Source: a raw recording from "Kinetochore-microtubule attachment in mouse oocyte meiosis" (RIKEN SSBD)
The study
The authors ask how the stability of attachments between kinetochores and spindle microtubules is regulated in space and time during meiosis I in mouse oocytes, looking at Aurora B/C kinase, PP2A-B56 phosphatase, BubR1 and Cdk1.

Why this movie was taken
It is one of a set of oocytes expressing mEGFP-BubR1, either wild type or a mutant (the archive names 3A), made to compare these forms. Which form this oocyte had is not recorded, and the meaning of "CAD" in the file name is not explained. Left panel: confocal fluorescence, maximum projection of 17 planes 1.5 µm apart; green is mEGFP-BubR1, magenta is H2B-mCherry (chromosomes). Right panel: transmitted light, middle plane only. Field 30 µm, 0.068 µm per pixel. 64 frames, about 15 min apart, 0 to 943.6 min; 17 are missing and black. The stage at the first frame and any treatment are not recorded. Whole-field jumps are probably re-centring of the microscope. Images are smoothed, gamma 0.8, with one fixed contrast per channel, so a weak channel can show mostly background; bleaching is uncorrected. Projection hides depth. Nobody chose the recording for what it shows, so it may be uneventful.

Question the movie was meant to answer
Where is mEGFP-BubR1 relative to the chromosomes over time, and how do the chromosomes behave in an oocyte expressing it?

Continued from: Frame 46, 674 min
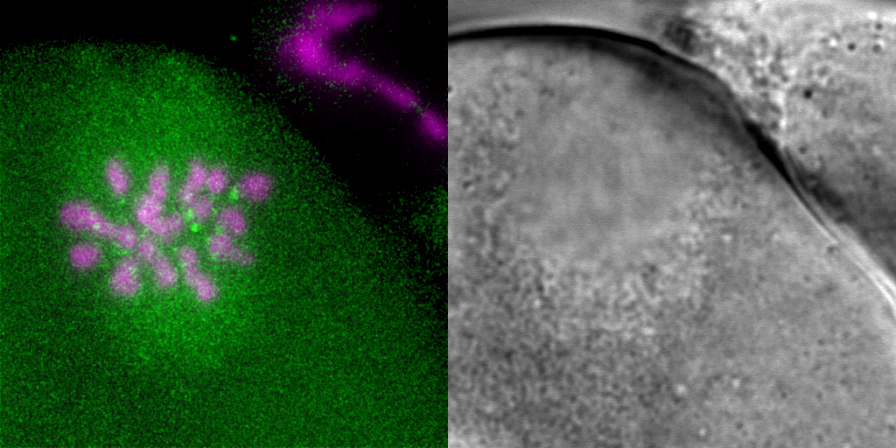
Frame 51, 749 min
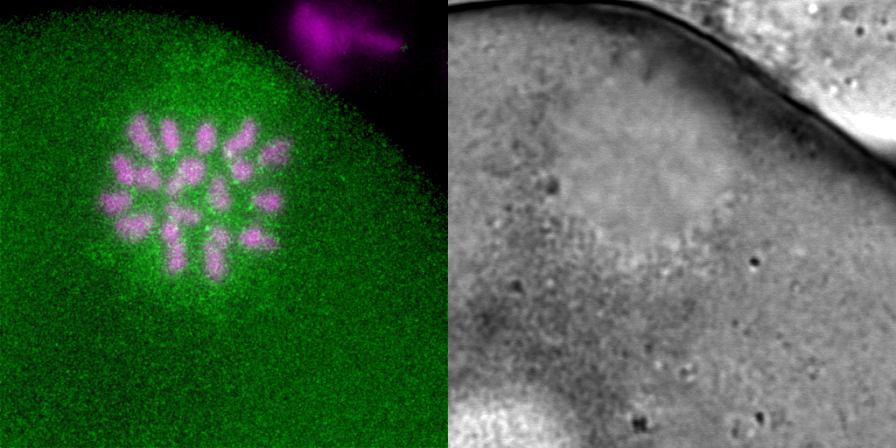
The oocyte's meiosis II spindle is still swinging and has shortened in view, with the dyads spread across its middle rather than in a clear plate. The diffuse mEGFP-BubR1 territory that probably marks the spindle has gone from about 20 by 12 µm to 17 by 12 µm, and its long axis has turned by roughly another 20°, toward the cortex. The dyads rounded from about 14 by 10 µm to 12.5 by 11 µm, mostly by 689 min, and became a more regular rosette by 734–749 min, with most outer dyads pointing outward.

Some tilt of the spindle in depth could shorten the territory and round the set, and a plate seen obliquely would look partly like this. The territory is still clearly elongated, however, and brighter along its axis than across it, so the spindle is not seen end-on. Dyads scattered along the axis are therefore at least as likely as a plate.

The brightest kinetochore foci have faded to a few weak ones since 674 min, while diffuse mEGFP-BubR1 has risen. This fits attachments stabilising better than bleaching, although depth may contribute. Sister chromatids have not visibly segregated; in mouse, unfertilised oocytes normally arrest at metaphase II.

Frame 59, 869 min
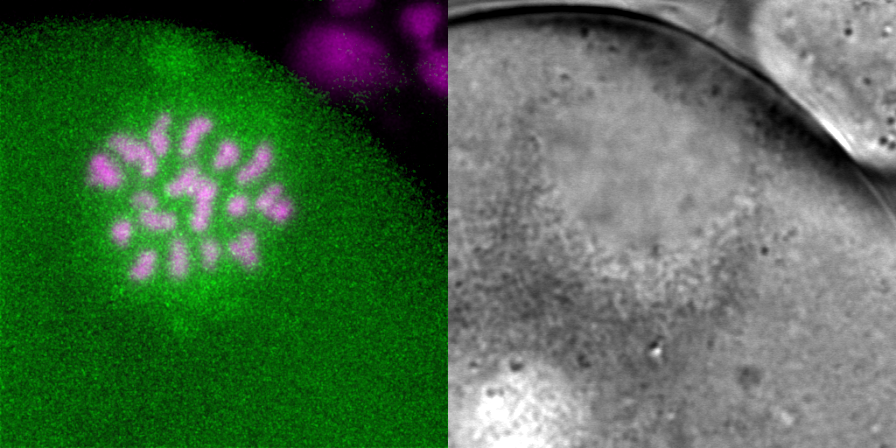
The oocyte remains in meiosis II without segregating its sisters, as expected of CSF arrest, but its spindle keeps rocking and its dyads keep rearranging. The diffuse mEGFP-BubR1 territory, steady at about 17 by 12–13 µm, swung by roughly 35° between 779 and 809 min and had largely swung back by 869 min. Its elongated shape shows that the axis lies partly in the imaging plane, with the dyads scattered along it as well as across it.

Within a set about 14 by 11.5 µm, several central dyads have gathered into an irregular chain, and one dyad extended toward the cortex by 839–854 min, then apparently drew back by 869 min. Unstable or unbalanced attachments could move dyads this way, although tilting can mimic some of it. In other mouse eggs, attachments become stable by the end of prometaphase II, yet more than a fifth stay merotelic or lateral (PMC6680117).

Only a few faint kinetochore foci appear intermittently, and at 869 min they hardly rise above the diffuse pool, which is still increasing; bleaching is therefore an unlikely reason for their loss.

The polar body's chromatin strand has become several rounded, smooth masses, suggesting fragmentation during degeneration or chromatin decondensing into separate nuclei. mEGFP-BubR1 remains nearly absent there.

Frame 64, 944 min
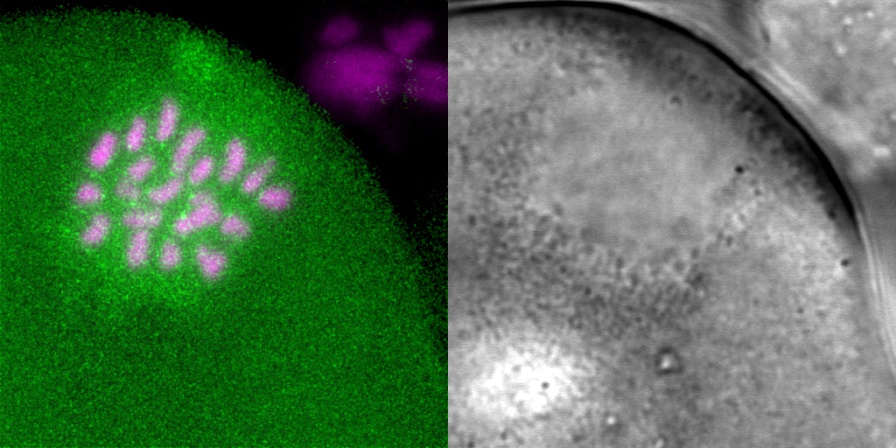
The oocyte is still holding in meiosis II, and its dyads have spread into a more orderly array without forming a tight plate. By 929 min the irregular central chain had mostly loosened into separate bodies. The set then changed little by 944 min, but still covers about 14 by 12 µm. Roughly 20 bodies are visible, as expected, though overlap prevents a karyotype.

Many rods now tilt the same way, parallel to the long axis of the diffuse mEGFP-BubR1 territory, which measures about 18 by 13 µm and has swung by roughly 25° since 869 min. The dyads are probably being oriented by a shared microtubule array, and they remain scattered along it; biorientation is unproven. A patch of mEGFP-BubR1 has sharpened close beneath the cortex. It could mark a spindle pole, but it lies somewhat to one side of the territory's long axis.

A few faint mEGFP-BubR1 foci at 884 and 929 min are barely detectable now, so kinetochore loading is low although the diffuse pool is at its highest. No sister separation has occurred, consistent with CSF arrest. Polar-body chromatin persists as smooth masses, almost without mEGFP-BubR1.

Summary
Kinetochores must exchange early, error-prone microtubule contacts for stable ones. BubR1 supports the checkpoint and recruits PP2A-B56, which opposes Aurora B/C. The oocyte began in prophase I arrest, with chromatin around its nucleolus, and very probably broke down its germinal vesicle between 30 and 45 min. By 105 min, mEGFP-BubR1 marked kinetochores on scattered bivalents. These formed an incomplete belt, turned progressively onto a shared axis from about 150 min, stretched by about 210 min and partly congressed by 255 min. Kinetochore signal declined gradually to about a third by 344 min, while alignment slackened somewhat. A remnant of roughly a quarter persisted to 404 min and vanished as homologues separated by 419 min, without a tight plate beforehand. A polar body formed by about 449 min.

The retained chromosomes stayed condensed without a visible nucleus, opened into a shell at 494 min and regained strong foci by 509 min. Between 539 and 599 min the diffuse mEGFP-BubR1 around them changed from a ball to a barrel, probably as the meiosis II spindle became bipolar. That barrel then kept swinging, while foci weakened, dyads rearranged and sisters stayed together to 944 min, consistent with CSF arrest. Spindle behaviour is inferred, since microtubules were unlabelled.

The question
The movie answers this partly. Localisation is clear: mEGFP-BubR1 was excluded from the nucleus without chromosomal foci at 0 min, sat at the ends of bivalents at near full strength from 105 to about 255 min, fell to a third by 344 min, disappeared at anaphase (419 min), returned at 509 min, and was barely detectable at kinetochores by 944 min. The diffuse pool in the oocyte grew overall, so bleaching does not explain these losses. Chromosomes individualised, stretched and segregated by 419 min despite loose alignment, so this oocyte's BubR1 form did not prevent anaphase I or polar body extrusion. Dyads remained scattered in meiosis II (659, 944 min). Another oocyte of the set kept clear kinetochore BubR1 and was still in meiosis I at 944 min, so outcomes differ, but forms are unrecorded and there is no control. The movie cannot show whether the construct caused the loose alignment, or reveal attachment stability or PP2A-B56 levels; in other mouse oocytes BubR1 can work without kinetochore localisation (PMC7072534).

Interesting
1. Anaphase I began with bivalents still spread over about 15 µm in projection, after most BubR1 had left kinetochores. Attachments may stabilise and satisfy the checkpoint away from the equator. Confidence in the misalignment is moderate: transmitted light suggests the array was tilted in depth, at least until about 359 min, so part of the spread may be projection. Test with 3D tracking, Mad1 or Mad2 imaging, cold-stable microtubule staining, chromosome counts, and wild-type, 3A and uninjected oocytes.

2. The probable meiosis II spindle rocked by up to about 35° within 30 min, and dyads still changed neighbours at 869 min, later sharing its axis without forming a plate. Sister attachments may be unstable or spindle forces unbalanced. Confidence in the rocking is good, in the attachment defect low, because projection hides depth. Test with labelled microtubules and kinetochores in 3D; labelled tubulin or a pole marker would also show whether the cortical mEGFP-BubR1 patch is a spindle pole.

3. The polar body lost most mEGFP-BubR1 around its chromatin between 539 and 644 min while keeping H2B-mCherry, and its chromatin later became smooth masses. Leakage during degeneration, fragmentation, protein destruction or nuclear reformation could explain this. The loss is fairly secure, its cause uncertain. Test with a membrane-integrity dye, caspase and lamin staining, and proteasome inhibition after extrusion.

